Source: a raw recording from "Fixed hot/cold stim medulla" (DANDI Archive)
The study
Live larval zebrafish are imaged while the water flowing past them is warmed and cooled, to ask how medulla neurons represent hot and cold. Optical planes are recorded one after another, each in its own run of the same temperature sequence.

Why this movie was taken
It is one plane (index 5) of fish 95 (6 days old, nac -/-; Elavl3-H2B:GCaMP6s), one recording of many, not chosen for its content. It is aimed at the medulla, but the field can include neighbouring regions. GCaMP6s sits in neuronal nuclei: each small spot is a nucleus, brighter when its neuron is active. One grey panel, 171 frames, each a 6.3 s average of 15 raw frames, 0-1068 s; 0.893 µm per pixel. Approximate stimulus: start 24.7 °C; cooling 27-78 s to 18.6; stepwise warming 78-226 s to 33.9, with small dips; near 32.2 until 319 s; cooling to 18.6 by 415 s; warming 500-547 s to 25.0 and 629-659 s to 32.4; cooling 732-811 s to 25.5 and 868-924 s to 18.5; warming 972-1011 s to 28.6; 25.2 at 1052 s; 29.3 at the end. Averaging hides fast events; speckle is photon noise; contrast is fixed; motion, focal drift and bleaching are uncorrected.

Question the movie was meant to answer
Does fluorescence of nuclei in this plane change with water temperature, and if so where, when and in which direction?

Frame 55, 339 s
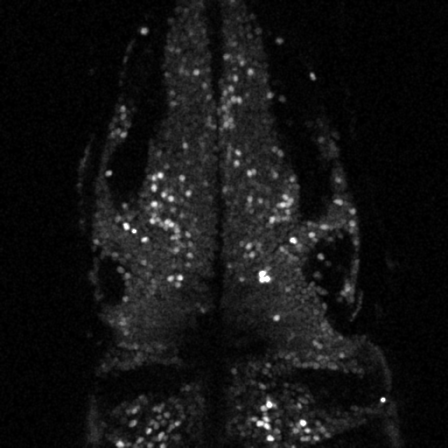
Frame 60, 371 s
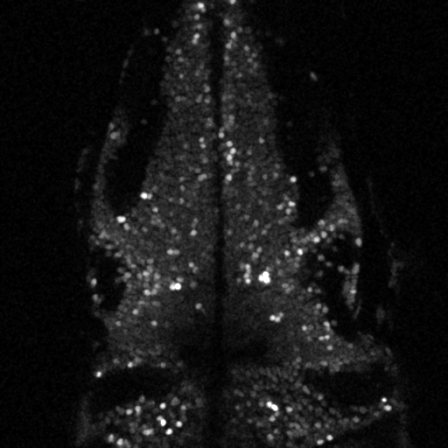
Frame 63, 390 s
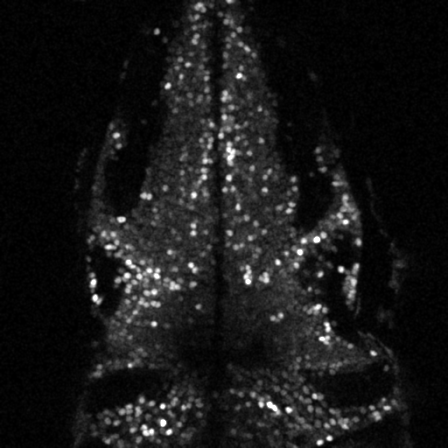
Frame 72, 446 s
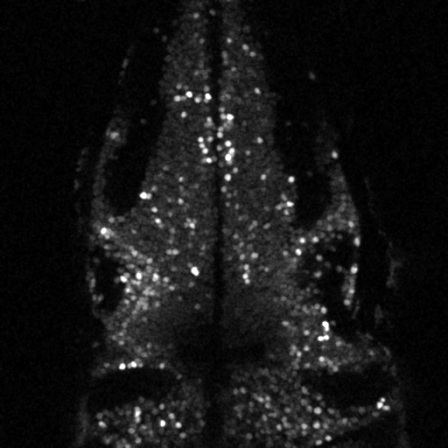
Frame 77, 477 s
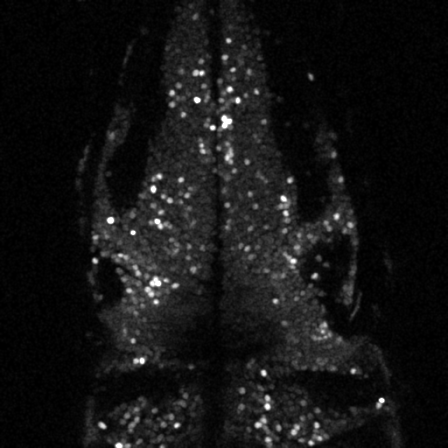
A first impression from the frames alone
Cold-active column directly medial to the slow warm trio: neighbouring cells exchange activity as the water cools. Seen: at 371 s the trio is intense and a column between it and the midline is faint. By 390-396 s the column is bright and the trio is fading, and at 427 s the column is strong and the trio is gone. A column at the same distance from the midline is also visible at 75-94 s and 930-942 s, and its mirrored partner is bright at 75-94, 427-452 and 905-942 s. It therefore recurs in all three cold episodes. The notes followed the trio but did not separate it from this column. Inference: this may be a small bilateral site where opposite thermal signals sit next to each other, perhaps with mutual inhibition or as premotor cells steering opposite behaviours.

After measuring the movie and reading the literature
Neighbouring warm and cold cells, no proven exchange
In one young zebrafish, three hindbrain cells that stay bright after warming lie beside three others that appear in the cold, but the two groups do not reliably trade activity, and much of the cold group's change follows the imaging plane moving in depth.

The decisive test, depth-matched imaging of this site, could not be run: neighbouring planes of this fish were not offered. Within that limit, the first reader saw something partly real. Near the rostral hindbrain midline of fish 95, three measured nuclei in a column and three in a lateral trio lie about 14 um apart. They are sharp together at 358-395 s and again at 791-829 s, so they are not one group that slid sideways. As the water cools from 27.5 to 19.5 C the column brightens from 0.13 to 0.83 and the trio falls from 0.93 to 0.19. Mirror-side spots follow each group, with correlations of 0.92 and 0.93.

The exchange does not hold. It appears in one of the two coolings in which both groups were bright. In the other, the column reaches only 0.28; when the water stops near 25 C both fade, giving a correlation of +0.46 instead of -0.61. In two of three cold episodes the column brightens with the trio already at baseline. Allowing for depth and temperature, the residual correlation is 0.09. Connections were not tested.

Focus is the second problem. The plane moves with temperature. An outline-based depth index accounts for 88% of the column's variation, with temperature adding nothing, but for 6% of the trio's. The column's brightest period lies at a depth that no other epoch checked reaches, and the warm frames are far from it, so its silence in heat was never seen in its own plane. It also peaks at 81-87 s, when the water is rewarming, and disappears at a steady 18.4 C. In favour of a cold preference, at similar but not proven equal depths it is 0.32-0.47 in four frames at 18-21 C and 0.15-0.19 in three at about 25 C; these frames were chosen after seeing the traces.

The trio is firmer. At similar depth and about 25 C it is 0.13 before any warming and 0.67-0.83 after sustained warmth, in two of two warm periods. Its slow rise and part of its fade also coincide with plane shifts, so the time course is less certain than the difference in level.

Adjacency is unremarkable: 145 of 226 active nuclei brighten into the cold, and warm cells are slightly farther from cold ones than chance predicts. None of five other movies gives a demonstrable match, and four could not test it; fish 71 has a loosely similar cluster in another plane.

The record gives no results and no source paper was found. The nearest paper opened concerns left-right opposition. I score this as neighbouring cells with different temperature responses, in one fish, heavily confounded by depth.

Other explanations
1. Focal change between layers. For the whole pattern about 15%; for much of the column's amplitude more likely than not. For: column R2 0.88 with depth, temperature adding nothing; column vanishes at steady 18.4 C. Against: both groups in focus together; trio at baseline in depth-similar frames 2, 14-16 and 72 but bright at 60, 129 and 131.
2. Mutual inhibition or a thermal toggle, about 5%. For: opposite slopes at 358-414 s. Against: both high at 370-376 s; both fall at 810-860 s (r +0.46); partial r +0.09; column brightens without trio in 2 of 3 cold episodes. Weak or one-sided interaction is not excluded.
3. Same cells displaced, under 1%: separate nuclei seen at once.
4. Special pairing. Of 226 active nuclei, 145 rose and 22 faded into the cold (59 neither); median warm-to-nearest-cold distance 13.0 px against 9.4 (7.5-11.2) for shuffled labels; a cold neighbour within 18 px for 82%, chance 93%. This came out against any excess of warm-cold adjacency. The classes share the focus confound.
5. Premotor steering role: no behaviour available; untested.

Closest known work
PMC10171858 (passages opened) is the nearest opened: the bilateral anterior hindbrain turning region recorded at 18-33 C, with positive ipsilateral and some negative contralateral couplings. Same species and temperature range; overlap of the region with this site is not established. Differs: opposition there is left versus right and temperature sets persistence; here both sides co-vary and differently responding cells lie on the same side. What is left as new is only the location of this warm/cold pair in one fish.
PMC12151342 (passages opened): larval zebrafish temperature processing with mixed-selectivity neurons, same line; the passages read describe no medulla cold cells or adjacent warm/cold groups.
PMC5985529 (Haesemeyer 2018, heat-evoked swimming circuit): attempted, not in the open collection; its ON/OFF hindbrain types are recalled only, so 'known kind' rests on established knowledge, not on a paper read here.
Palieri 2024 (preoptic/habenula): not opened; the id tried gave an unrelated paper.

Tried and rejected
Whole-field registration jumped at a few frames; regional registration used. Texture similarity rejected as sole depth index because active cells contaminate it; outline index added. Anticorrelation in frames 57-73 rejected as evidence of exchange since it reverses in frames 126-138. Neighbour-distance test came out against special pairing. Fish 71 near-match rejected as replication. The linear depth model cannot separate depth from temperature at 376-439 s.
Could the data handling have made it? The 6.3 s averaging and 0.8 px smoothing are too fine to create changes lasting minutes; gamma was inverted; saturation flattens the trio's plateau and column's peak. There is no projection, but a single uncorrected plane moving with temperature could make much of the column's time course. Frames 60-69 are an excerpt: the opposite trend there does not hold in the next cooling.

